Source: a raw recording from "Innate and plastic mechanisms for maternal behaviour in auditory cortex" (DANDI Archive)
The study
Virgin female mice can learn to retrieve isolated pups while co-housed with a mother and litter. The authors image calcium in excitatory or inhibitory neurons of the auditory cortex of female mice while playing pure tones, pup distress calls, or calls with altered tempo, and ask how much of the sensitivity to pup calls is innate and how experience and oxytocin shape it.

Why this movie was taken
It is one of many recordings made to compare responses across sounds, cell types and experience. Mouse EV35 (C57BL/6) is a pup-experienced, co-housed virgin; left auditory cortex, in vivo, two-photon. The single grey panel shows a calcium indicator (not named) in excitatory neurons; a cell brightens as calcium rises with firing. Prototypical pup calls (the commonest interval between syllables; session label lists 71b, j6a, 61f) were played, but sound times are not stored, so no change can be tied to a call. 232 frames, about 0.26 s apart, 0 to 59.14 s, excerpted from raw frames 468-701 of 1220. Three-frame running mean (0.8 s) and slight smoothing blur brief events; contrast is fixed; motion and bleaching are uncorrected. Scale unknown. The excerpt was not chosen for its content and may be uneventful.

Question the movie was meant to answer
Do excitatory neurons in an experienced female change in brightness while pup calls are played, and if so which cells, when and for how long?

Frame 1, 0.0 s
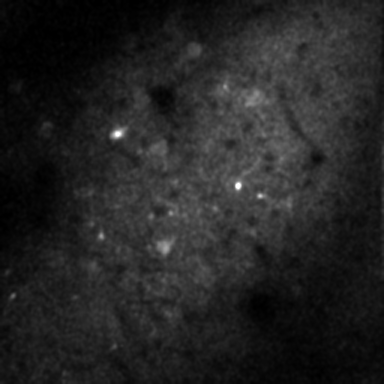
Excitatory neurons of the left auditory cortex carry a calcium indicator here, in a virgin female that has lived with a mother and her litter. When such a cell fires, voltage-gated channels admit calcium, the indicator binds it and the soma brightens within a fraction of a second, then fades more slowly as calcium is pumped out. In other work on auditory cortex, excitatory firing to sound is sparse and held in check by local inhibition, and co-housing and oxytocin are thought to reshape that balance for pup calls. The recording asks which cells respond, and for how long.

At this moment most of the population looks quiet. Diffuse glow from neuropil, the mesh of dendrites and axons, dominates, and only a few somata rise faintly above it, including a roughly triangular one with a short process, probably a pyramidal cell. Small dark round gaps are probably unlabelled cells or nuclei; the larger voids and the thin dark track are probably blood vessels, whose blood lacks indicator. Several compact spots are very bright, one beside a thin neurite. They could be active cells or processes, or indicator-filled, unhealthy or autofluorescent structures; a single frame cannot separate high calcium from high resting fluorescence, so change over time must decide.

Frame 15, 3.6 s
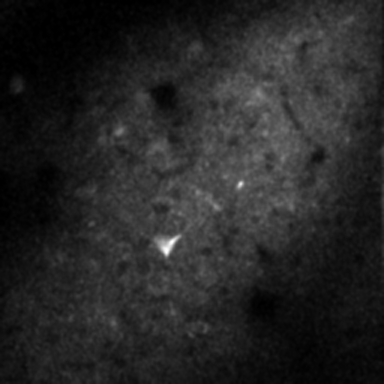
The triangular neuron has probably just fired a burst. Its soma dims slightly until about 2.3 s, then brightens strongly by 3.1 s and is still bright at 3.6 s, together with the process leaving one corner. Calcium rising in both soma and process fits spikes that open voltage-gated channels in the cell body and travel back into a dendrite, and supports reading it as a pyramidal cell. Its neighbours do not brighten with it, so this begins as one sparse response. By 3.6 s, however, the neuropil is also starting to glow more, mostly in the far tissue, so wider synaptic or axonal activity may be joining in. No call can be assigned.

The bright oval body near the large vessel fades steadily over the same 3.6 s, as expected if calcium is being cleared after earlier firing, which makes a fixed autofluorescent deposit less likely. Another compact spot peaks near 1.5 s and has lost about two thirds of its extra brightness by 3.1 s, perhaps a brief event in a process. Small focus shifts could contribute to such spots, but hardly to the neuron's large, isolated rise. The central spot persists, dimmer, and remains unexplained.

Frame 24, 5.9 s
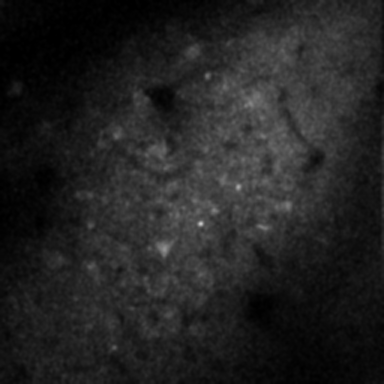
Activity briefly sweeps the whole local network. The neuropil, the mesh of dendrites and axons, brightens by about 15 to 20% over most of the tissue and about 30% in the far tissue at 4.1 s, then loses half of this within about half a second, while blood vessels stay dark. That speed and breadth suggest many processes gaining calcium together, probably a volley of shared input.

A scattered minority of cells stands out within it by 4.1 to 4.6 s: a soma beyond the triangular cell, seen at 3.6 s as a faint ring (probably cytoplasm around an unlabelled nucleus), a body beside the oval one, a short row of bright neurite segments in the central tissue and several puncta, perhaps cut dendrites or axons. All fade over the next second, as calcium should, while most somata stay quiet. The tissue also slides slightly at this moment, so a small focus shift may help reveal some of these, but cannot easily explain the broad neuropil rise.

The triangular neuron fades from 3.6 s, losing half its extra brightness in about 1.5 s. Pumps and exchangers normally remove calcium within a second or two, so its firing has probably stopped or slowed. A spot and streak at 5.6 to 5.9 s may be focus-related. No change can be assigned to a call.

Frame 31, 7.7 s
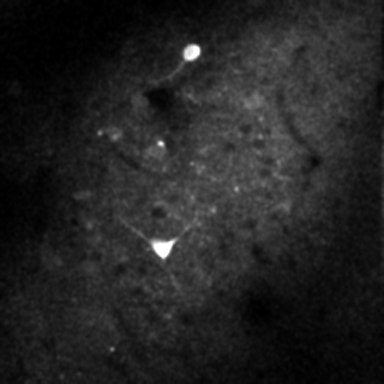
Two separated excitatory neurons now fire strongly and almost together. The triangular cell and a round soma beyond the large vessel rise slightly by 6.7 s, jump by 7.2 s and stay bright to 7.7 s, which suggests sustained firing or slow clearance. The averaging hides which led.

The triangular cell's second response is larger than its first: calcium now marks two upper processes and faintly a lower one, as expected if spikes travel back into dendrites. The round cell shows a dimmer centre, probably a nucleus that excludes indicator, and one process. Shared input could recruit both cells, but so could chance, and no call can be assigned. Most neighbours and the neuropil do not brighten, so firing remains sparse.

The bright spot near the triangular cell is gone by 7.2 s, while another grows beside a dim soma from 7.4 s. Shifting dark gaps and the fading vessel track show that focus is changing, which could explain these spots and help reveal the dendrites, but hardly both somatic surges.

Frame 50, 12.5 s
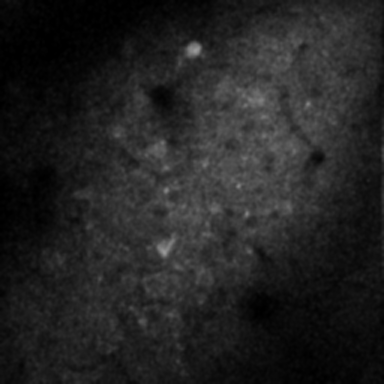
The two neurons that fired together now wind down together, probably clearing a large calcium load. Both somata dim steadily from 7.7 s without a new rise, yet remain above the neuropil at 12.5 s. That is slower than the triangular cell's first recovery, so the "second or two" given earlier was too short here; heavier buffering, slow release from the indicator or a few trailing spikes could each prolong it. The triangular cell's long dendrites fade by about 9.2 s, before its soma, as expected of thin processes with more membrane per volume.

Meanwhile thin neurites and puncta brighten in turn: a long process beyond the large vessel at 8.4 to 9.2 s, central spots by 9.2 to 10.2 s, then a branched segment beside the triangular cell at 11.0 to 11.8 s. Most are gone by 12.5 s. Dark gaps hold fairly steady until 11.8 s, favouring calcium in processes of cells outside this plane, though the focus shift by 12.5 s may hasten their loss. No population response appears.

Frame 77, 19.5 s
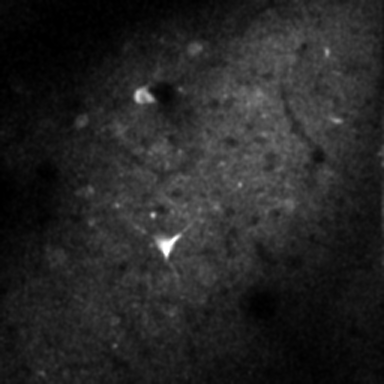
The triangular neuron fires its third and most extensive response. Its calcium falls nearly to the neuropil level by 14.8 s and stays low through 17.2 s, so the earlier load has been cleared. By 18.4 s the soma is brilliant, with two long upper dendrites and a fine lower process filled, probably by back-propagating spikes. By 19.5 s the dendrites are fading while the soma stays bright, repeating the earlier order of recovery.

The round cell that surged with it at 7.2 s only keeps dimming, which weakens the idea of a fixed shared drive. Instead, a soma against the large vessel, inconspicuous at 18.4 s, is bright at 19.5 s around a dimmer centre, probably its nucleus. It has probably just fired, about a second behind; a fainter ring-like soma farther out also appears.

Before this, the neuropil brightens across the field by about 10 to 17% at 14.8 s, again within a second and with dark vessels unchanged, so many processes probably receive input together while few somata respond. Between the large vessel and the thin vessel track, a pair of bright lobes grows with it, peaks near 15.9 s and fades by 17.2 s, probably dendrites or the edge of a cell there. Somatic firing remains sparse.

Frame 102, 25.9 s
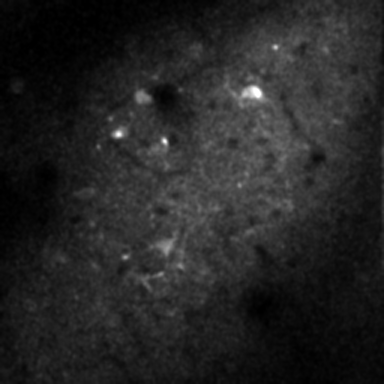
Firing passes to another excitatory neuron while the two recently active cells recover. The soma against the large vessel rose about 1.3 s after the triangular cell and is at its brightest by 20.2 s, when the triangular cell is still brilliant; both begin to fade by about 21 s, so their onsets, not their peaks, show the order. Both then lose calcium over several seconds, although the triangular soma and a short upper process brighten again modestly near 23.6 to 24.1 s, perhaps from a few more spikes. The neuropil also swells slightly near 21 s.

Between the large vessel and the thin vessel track, a branch appears at 23.3 s and peaks near 24 s beside a faint soma. By 24.8 s the soma is brilliant, with processes on both sides, as the branch is already fading, and by 25.9 s mainly the soma stays bright. Thin dendrites gain and lose calcium faster than a cell body, so back-propagating spikes could explain this; because the branch leads by about a second, synaptic input or a local dendritic event starting there is at least as likely.

The oval body near the large vessel, at rest since its early fade, begins a new steep rise at 25.6 s and is bright by 25.9 s, probably firing again. A branched segment below the triangular cell is probably an active process, though focus could contribute. Most neurons stay quiet.

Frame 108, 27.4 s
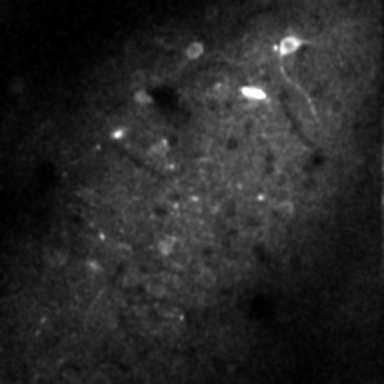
A small set of excitatory neurons in the outer part of the field now fires almost together. The oval body near the large vessel leads: it reaches its peak at 26.4 to 26.6 s and is clearing calcium by 27.4 s, so this compact structure is active rather than a deposit. Beside the thin vessel track, a soma not discernible at 26.6 s emerges by 26.9 s and is brilliant by 27.4 s. Its dim centre persists as the cytoplasm brightens, a good sign of an indicator-free nucleus, and a long neurite fills with it, probably a dendrite invaded by spikes. Beyond the large vessel, the round cell that surged near 7 s, quiet for the last several seconds, becomes a ring and begins a weaker second rise.

The neuron between the two vessels fades slightly until 26.6 s, then a brilliant elongated body replaces its dome-shaped outline by 27.1 s. This may be renewed firing, but the altered shape suggests that another plane or an overlapping cell contributes.

The neuropil brightens across the field at the same time, by about 10 to 14% at 27.4 s, so these cells probably share a volley of input; no call can be assigned. The triangular cell dims and its lower branches vanish as scattered puncta appear, so a small focus shift may also be under way.

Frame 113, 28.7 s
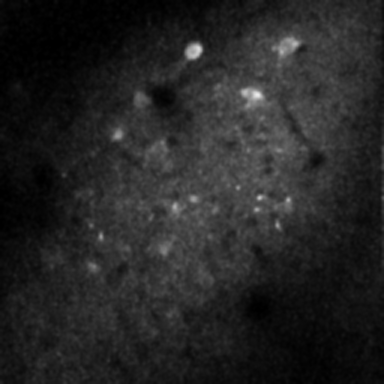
The excitatory neurons that began firing close together now diverge. The ring-shaped soma nearer the large vessel keeps gaining calcium through 28.7 s, probably from continued firing, with a faint process pointing toward the vessel. Meanwhile the soma beside the thin vessel track dims steadily; its long dendrite fades first and is nearly gone by 28.2 s, fitting faster clearance in a thin process. "Almost together" therefore describes their onsets at best: the two responses peak at least a second apart, which weakens the case for one brief shared volley.

The elongated body between the vessels also dims, and by 28.7 s it looks like an uneven cap on a fainter soma. That favours an overlapping structure or a shifted plane over simple renewed firing of the earlier cell.

Focus is still moving: the thin-vessel soma loses its sharp ring and fine lower-field detail blurs. This may exaggerate the fading and reveal the new puncta beyond the central spots by 28.4 to 28.7 s. Most neurons stay quiet.

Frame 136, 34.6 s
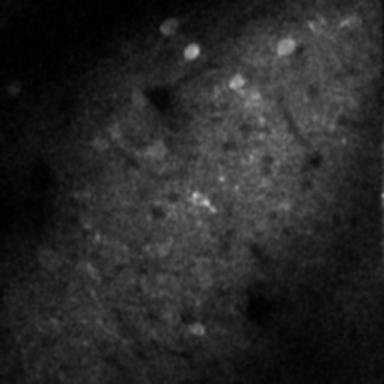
Two outer cells fire again before the network is swept by another broad event. The round, ring-shaped soma nearer the large vessel falls to about two thirds of its extra brightness by 30.7 s, then climbs again to a slightly higher peak at 32.3 s with its process refilled, so renewed spikes explain its long glow; it lay near the neuropil level before 27 s, which argues against heavy resting fluorescence. The thin-vessel soma gives a small rise near 31.2 s, clears until 32.8 s, then brightens sharply by 33.5 s and is dimming at 34.6 s. The body between the vessels fades and regains a patchy signal at 33.5 s, and nearby neuropil rises with this pair by about 10%.

By 34.6 s neuropil is rising over the whole field, by about 20%, and several structures join: a soma beside the between-vessel body, an outermost round soma, one far below, branched processes at the outer edge and a short central branch. Several of these, including the far soma, the central branch and neighbouring puncta, occupy the same places as those that lit near 4.1 s. The tissue again slides slightly, so a return to the same depth could help, but the broad neuropil rise favours the same small group being recruited again. The triangular neuron, bright in the earlier event, is silent in this one. No call can be assigned.

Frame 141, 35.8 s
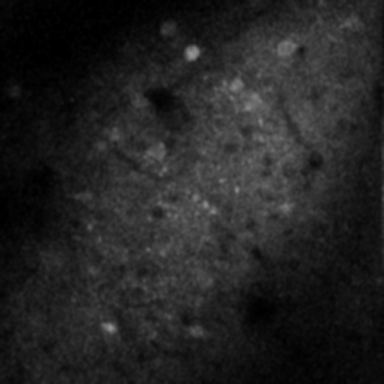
A network-wide event peaks and ends within about a second. Neuropil is 13 to 25% brighter than its resting level at 34.8 s, most strongly in the far tissue, and has lost most of this by 35.6 s, while vessels stay dark. The soma beside the between-vessel body and the soma far below peak with it at 34.8 to 35.1 s, then lose most of their brightness by 35.8 s. The short central branch peaks at 34.8 s and is only a row of faint puncta by 35.8 s. This shared rise and fall, with nearly the same layout and the same strong far neuropil as the event near 4.1 s, supports repeated recruitment of one small group. The tissue slides slightly both times, so returning to one depth may contribute, but lost focus would not dim the neuropil so evenly.

The thin-vessel soma continues to clear calcium after its second burst; the ring-shaped soma dims slowly too, its last firing apparently over.

Far below, a compact body emerges by 35.3 s and brightens to 35.8 s where a faint oblique neurite ran at 34.8 to 35.1 s. It is the site of the spot that flashed near 1.5 s, so it is probably an active cell or dendrite, though a focus shift could have uncovered it.

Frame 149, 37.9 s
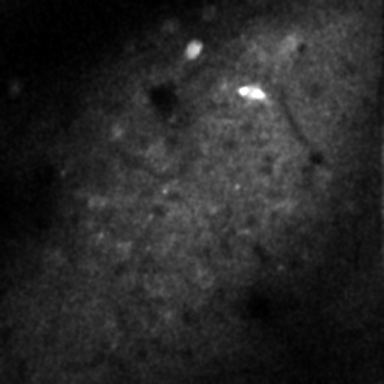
Two excitatory neurons probably fire together, within another field-wide rise of activity. Between the vessels, a two-lobed body emerges from near neuropil brightness at 37.1 s, is clear by 37.4 s and brilliant at 37.9 s. The lobes may be a soma and a thick dendrite, or two touching cells. Over the same half second the ring-shaped soma nearer the large vessel, which had lost about half its extra brightness since 34.8 s, brightens again, its fourth rise of the recording. These two sites also rose together near 27 s, so they may share input, although two coincidences are weak evidence and both came near focus changes.

The neuropil brightens with them, by about 10 to 15% across the field by 37.9 s, and the thin-vessel soma gains a little signal. The two cells are therefore the strongest responders in a wider volley rather than an isolated pair; other somata stay near rest, so somatic firing remains sparse.

The preceding lull is less certain. The thin-vessel soma blurs, and the compact body far below and the central puncta largely vanish between 36.1 and 36.6 s, as the dark gaps and large vessel change. Lost focus explains that better than clearance in all of them at once.

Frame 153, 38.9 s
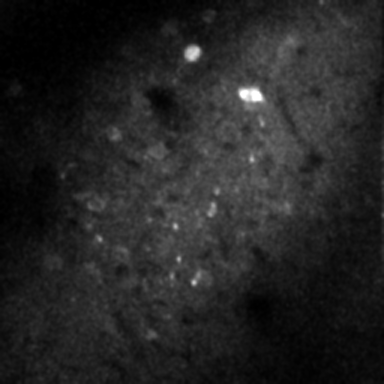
The two outer excitatory neurons hold a high calcium load while the network event around them ends. Neuropil peaks at about 38.1 s, some 13 to 16% above rest, and is nearly back by 38.9 s. The two-lobed body between the vessels stays brilliant for the whole second, so it may still be firing, or its indicator may be releasing calcium slowly; it is too bright here to reveal small further rises. Its lobes merge, then by 38.7 to 38.9 s separate into similar halves above a dimmer skirt. That makes two touching cells somewhat more likely than a soma with a thick dendrite, though a changing plane through one cell could look the same. The ring-shaped soma peaks near 38.1 s and stays bright, now rounder and evenly filled, so its ring is not a fixed feature.

From 38.4 s, scattered puncta emerge across the central and far tissue, while two earlier spots vanish. They may be dendrites crossing the plane, but they keep brightening as the neuropil falls, faint ring-like somata sharpen and the tissue slides at the same time, so focus shift explains them better than coordinated firing.

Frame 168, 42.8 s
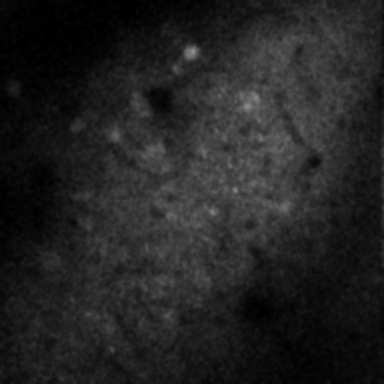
The two outer excitatory neurons stop accumulating calcium and return toward rest, leaving the population in a lull. The two-lobed body between the vessels dims from 39.4 s and loses most of its brightness by 41.0 s, probably as firing ends and calcium is pumped out. A broader, grainy patch remains, perhaps the fainter soma noted beneath it earlier. The soma nearer the large vessel declines more gradually and is still clearly above the neuropil at 42.8 s, so the pair's near-simultaneous rise does not extend to a shared recovery.

Against the large vessel, a small patch brightens by 40.2 s and is nearly gone by 41.5 s, possibly a brief response in the cell that fired there near 20 s. The oval body below that vessel, which fired near 26 s, brightens modestly from 41.5 s, peaks at 42.0 s and fades within a second, probably a few spikes with no partner.

The central and far puncta vanish together by 40.2 s as dark gaps change, again favouring a focus shift, which could also exaggerate the two-lobed body's decline. The neuropil shows no surge.

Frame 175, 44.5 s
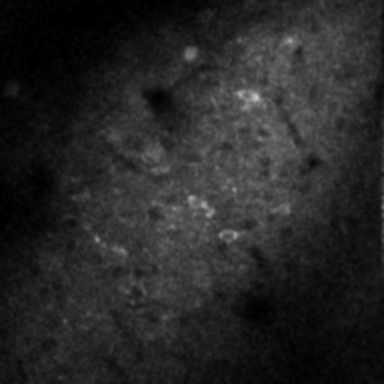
The lull ends as a new field-wide rise of activity begins, with a few excitatory neurons standing out. Neuropil climbs from 44.0 s and is about 10 to 16% above rest by 44.5 s, strongest in the outer tissue. The grainy patch between the vessels sinks to a blur at 43.5 s, then brightens from 44.0 s into a sharp ring with two bright flanks by 44.5 s. Its dim centre is probably a nucleus, so one cell with calcium in its cytoplasm now fits this site better than the two touching cells suggested earlier, unless a different cell has come into view.

A beaded neurite in the far tissue appears by 44.3 s. By 44.5 s a small ring-shaped soma and a short row of bright beads, perhaps a dendrite, stand out in the central tissue. The beads lie where the central branch lit near 4.1 and 34.8 s, again during a neuropil rise; the far soma that accompanied them then is absent, so the group is not fixed.

Dark gaps and the thin vessel blur at 43.5 s and then sharpen, so a focus shift may have revealed some of these structures and exaggerated their rise. The soma nearer the large vessel keeps dimming slowly.

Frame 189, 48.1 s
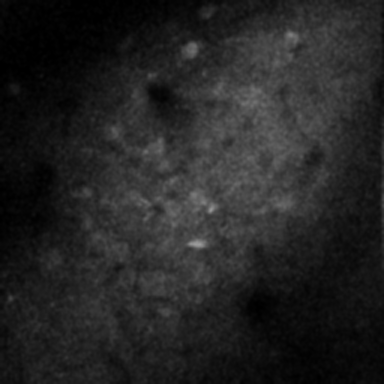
A brief co-active episode in the central tissue probably ends here, leaving mostly quiet neurons. Neuropil peaks at about 45.1 s, some 14 to 17% above rest, and the bead row and small ring-shaped soma keep brightening until about then, fade by 45.8 s, and the soma is gone by 46.3 s. Their shared rise and fall with the surrounding mesh fits a short volley followed by calcium clearance, perhaps in a neuron and a nearby dendrite, though nothing shows that they belong to one cell. The ring between the vessels is already dimming at 45.1 s, so this group does not peak together.

Near the vanished soma, but clearly displaced from it, an elongated body appears by 46.3 s, weakens around 47.6 s and is brighter again at 48.1 s. It is probably a different cell or thick dendrite, possibly firing twice. A short oblique neurite and several puncta peak near 46.9 s, during a second, weaker rise in the outer and central neuropil of about 10%, then fade.

Dark gaps and the thin vessel blur and sharpen repeatedly, and the tissue is less steady here than at any other time, so focus shift could contribute to every local change. The soma nearer the large vessel holds a modest glow.

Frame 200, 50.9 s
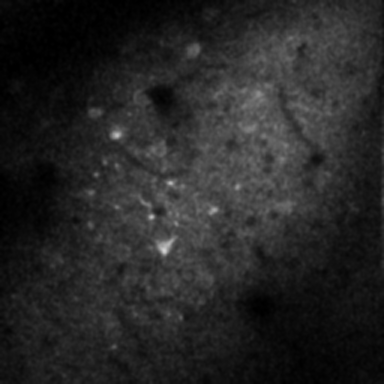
The triangular neuron probably fires a fresh burst, its fourth clear response. Its soma is barely discernible at 48.1 s, faint at 48.6 s and brilliant by 49.2 s, with two upper dendrites and a lower process filled, as expected of back-propagating spikes. The dendrites are fading by 49.9 s and nearly gone by 50.4 s, while the soma is still dimming at 50.9 s, the same order of recovery as before. Vessel edges and dark gaps sharpen as the soma fades, so clearance explains the decline better than lost focus, though refocusing may have helped reveal the onset. The neuropil does not rise with this burst, so the cell fires largely on its own.

The elongated body nearby loses its signal as this burst begins. A short neurite beside a dark gap peaks near 49.9 s, then thins. By 50.9 s the compact body below the large vessel, the oval one that fired near 26 s, has brightened and puncta have multiplied, as neuropil rises by about 10% in the central and outer tissue. Shared input could link these, though the emerging vessel track means that a plane shift may contribute. Most somata stay quiet.

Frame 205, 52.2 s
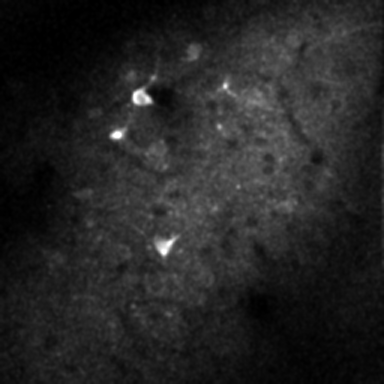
A small group of excitatory neurons probably fires in quick succession, the compact body below the large vessel leading. It brightens through about 51.5 s, gains a short process and stays brilliant while the adjoining vessel edge holds steady, so calcium entry now explains it better than the plane shift favoured at 50.9 s. The soma against the large vessel follows: a faint outline until 51.5 s, it rises from 51.7 s and is brilliant by 52.2 s, with a process extending past the vessel. Because that outline was already in view, its rise is hard to attribute to focus. Its dim centre stands out again, restoring some support for a nucleus.

The triangular neuron stops dimming and brightens again from about 51.7 s, probably from renewed spikes before its last load cleared. A branched process also appears then, while a compact spot peaks near 51.5 to 51.7 s and fades.

Shared input could recruit these cells in turn, but no call can be assigned. The central puncta fade, perhaps partly through focus, and the neuropil shows no surge.

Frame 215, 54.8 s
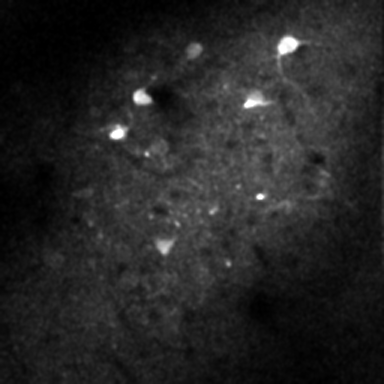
Firing spreads to the outer excitatory neurons while some earlier responders recover. The body between the vessels brightens first, from a diffuse patch at 53.0 s to a sharp wedge by 53.5 s, and after a brief dip brightens again by 54.8 s. The thin-vessel soma follows: a faint disc at 52.2 s, it is a ring at 53.5 s and brilliant by 54.0 s, with a long curved dendrite probably filled by back-propagating spikes. That dendrite is fading by 54.8 s while the soma stays bright. The surrounding outer neuropil rises by about 14% at 54.0 s, with little change elsewhere. These two cells also fired close together near 27 s and 33.5 s, each time with a rise in the same neuropil, which modestly strengthens the case for locally shared input, though no call can be assigned.

The wedge sits against a dimmer dome and brightens more strongly, so two overlapping cells again fit this site better than the single ring-shaped cell suggested at 44.5 s.

The triangular neuron and vessel-side soma dim, but the compact body below the large vessel brightens again from 54.0 s, probably firing a second time. A beaded neurite peaks near 53.5 s and fades. The pattern of dark gaps stays steady here, so focus shift is a weak explanation for the new central spot and puncta, although the thin vessel track fades.

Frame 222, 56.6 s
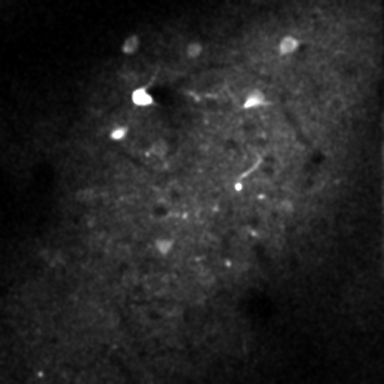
The soma against the large vessel probably fires again before its last calcium load has cleared. It is still dimming slightly at 55.0 s, then is brilliant by 55.6 to 55.8 s with its process past the vessel refilled, as back-propagating spikes would do. Over the same half second, a spot in the central tissue brightens and a curved neurite appears beside it, both gaining signal until about 56.3 s. The spot was already faintly visible, so calcium entry is likely; it may be where a dendrite turns out of the plane. A small outer soma also brightens, from 55.6 s onward, and by 56.3 s a branched process between the vessels emerges. The neuropil does not rise with them, so these look like separate responses rather than one volley.

The thin-vessel soma recovers meanwhile: its dendrite is gone by 55.8 s, and the dimming soma shows a ring again, probably cytoplasm around a nucleus. The triangular cell loses about half of its remaining signal and the wedge between the vessels dims slightly. The compact body below the large vessel is still too bright to show a clear decline after its second response.

The dark gaps hold steady, so focus shift is a weak explanation for the new soma and processes, although the thin vessel track returns by 56.1 s.

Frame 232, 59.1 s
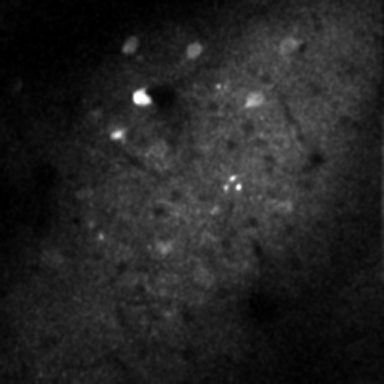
The recording ends with the recent responders clearing calcium at different speeds. Thin processes recover first: the vessel-side soma's process, the branch between the vessels and the curved central neurite are nearly gone by 57.9 s. The thin-vessel soma sinks close to the neuropil by 59.1 s, while the compact body below the large vessel and the triangular cell dim more gradually. The vessel-side soma stays brilliant; it is too bright here to tell continued firing from slow clearance. The wedge between the vessels fades more than the dome behind it, again fitting two overlapping structures, though a thick dendrite leaving one soma would fade first too.

New activity is slight. A faint outer soma flickers near 57.3 s, the round cell beyond the large vessel brightens modestly by 58.4 to 58.6 s, and two puncta emerge beside the persistent central spot from 58.4 s, probably a beaded process gaining calcium.

Over the minute, small, changing sets of excitatory neurons fired, some repeatedly, staying bright for about one to several seconds. Several brief rises in neuropil swept much of the field, so sparse somatic firing sat on wider network events. Without call times none can be called a response to pup calls.

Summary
Excitatory neurons in the auditory cortex admit calcium when they spike, so somata brighten quickly and dim as calcium is cleared. Over the minute, small, changing sets of cells became active. The triangular neuron, probably pyramidal, brightened by 3.1 s, 7.2 s, 18.4 s and 49.2 s, and again near 52 s; its processes filled with its larger responses, probably through back-propagating spikes. The round cell beyond the large vessel rose near 7, 28, 32 and 38 s, the soma against that vessel near 19.5, 52 and 55.8 s, and the compact oval body below it near 26, 51 and 54.5 s. Cells near the thin vessel were active near 27, 33.5, 38 and 53 to 54 s.

The neuropil was not quiet. It rose across the field by about 10 to 30% near 4.1, 14.8, 27.4, 34.8, 38.1 and 45.1 s, with half-falls of half a second to a second, and more weakly or locally near 21, 33.3, 47, 50.9 and 54 s. In rodent auditory cortex, spiking often comes in brief network events or "packets" (PMC4168681), which these may resemble. The imaging plane moved, especially at 45 to 48 s, but the rises near 14.8, 50.9 and 54 s came with little movement, and dark tissue did not brighten with them.

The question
The movie answers this partly. Some excitatory neurons of this experienced female do change in brightness during the call session. The triangular neuron (2.3 to 3.6 s, 6.7 to 7.7 s, 17.4 to 18.7 s, 48.4 to 49.4 s), the vessel-side soma (18.7 to 20.2 s, 51.5 to 52.5 s, 55.0 to 55.8 s), the round cell and the oval body are the clearest. The body between the vessels is less secure because its outline changed and cells may overlap. Rises take about half a second to two seconds, and somata lose half their signal in about 1.5 to 4 s when they do not fire again; averaging and the display ceiling blur firing duration.

Whether pup calls caused any of this is not answered, because call times, a silent control and a naive animal are missing.

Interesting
1. The triangular neuron's dendrites repeatedly lose calcium before its soma (7.7 to 9.2 s, 18.7 to 21 s, 49.2 to 50.4 s). In mouse visual cortex, somatic calcium signals also rise and decay more slowly than dendritic ones, and differing calcium buffering is one cause (PMC6974354). I am confident of the order, less of the cause here. Faster, motion-corrected volumetric imaging with somatic recording could test it.

2. The field-wide event at 34.8 s nearly repeats the layout of the one at 4.1 s: the same far soma, central branch and puncta, with the strongest neuropil rise in the far tissue (pattern correlation 0.67; no moment outside the two events exceeds about 0.2). One small group may be recruited repeatedly. Confidence is moderate that the pattern repeats, lower on why, since the tissue slid both times and may have returned to one depth. Aligning such events to call times, with z-stacks, would test this.

3. The body between the vessels and the thin-vessel soma rise close together near 27 s, 33.5 s and 53 to 54 s, each time with the neuropil around them. Yet their rises coincide no more than chance when one trace is shifted against the other (about one shift in eight does as well), so confidence in a special link is low. Longer recordings with tissue motion measured would test it.

4. The compact oval body fades from 0.0 s, is at rest by 19.5 s, and rises again near 26, 42, 51 and 54.5 s, so it is an active cell or process rather than a deposit (confidence high). The central spot is bright at both ends of the recording and is less certain.

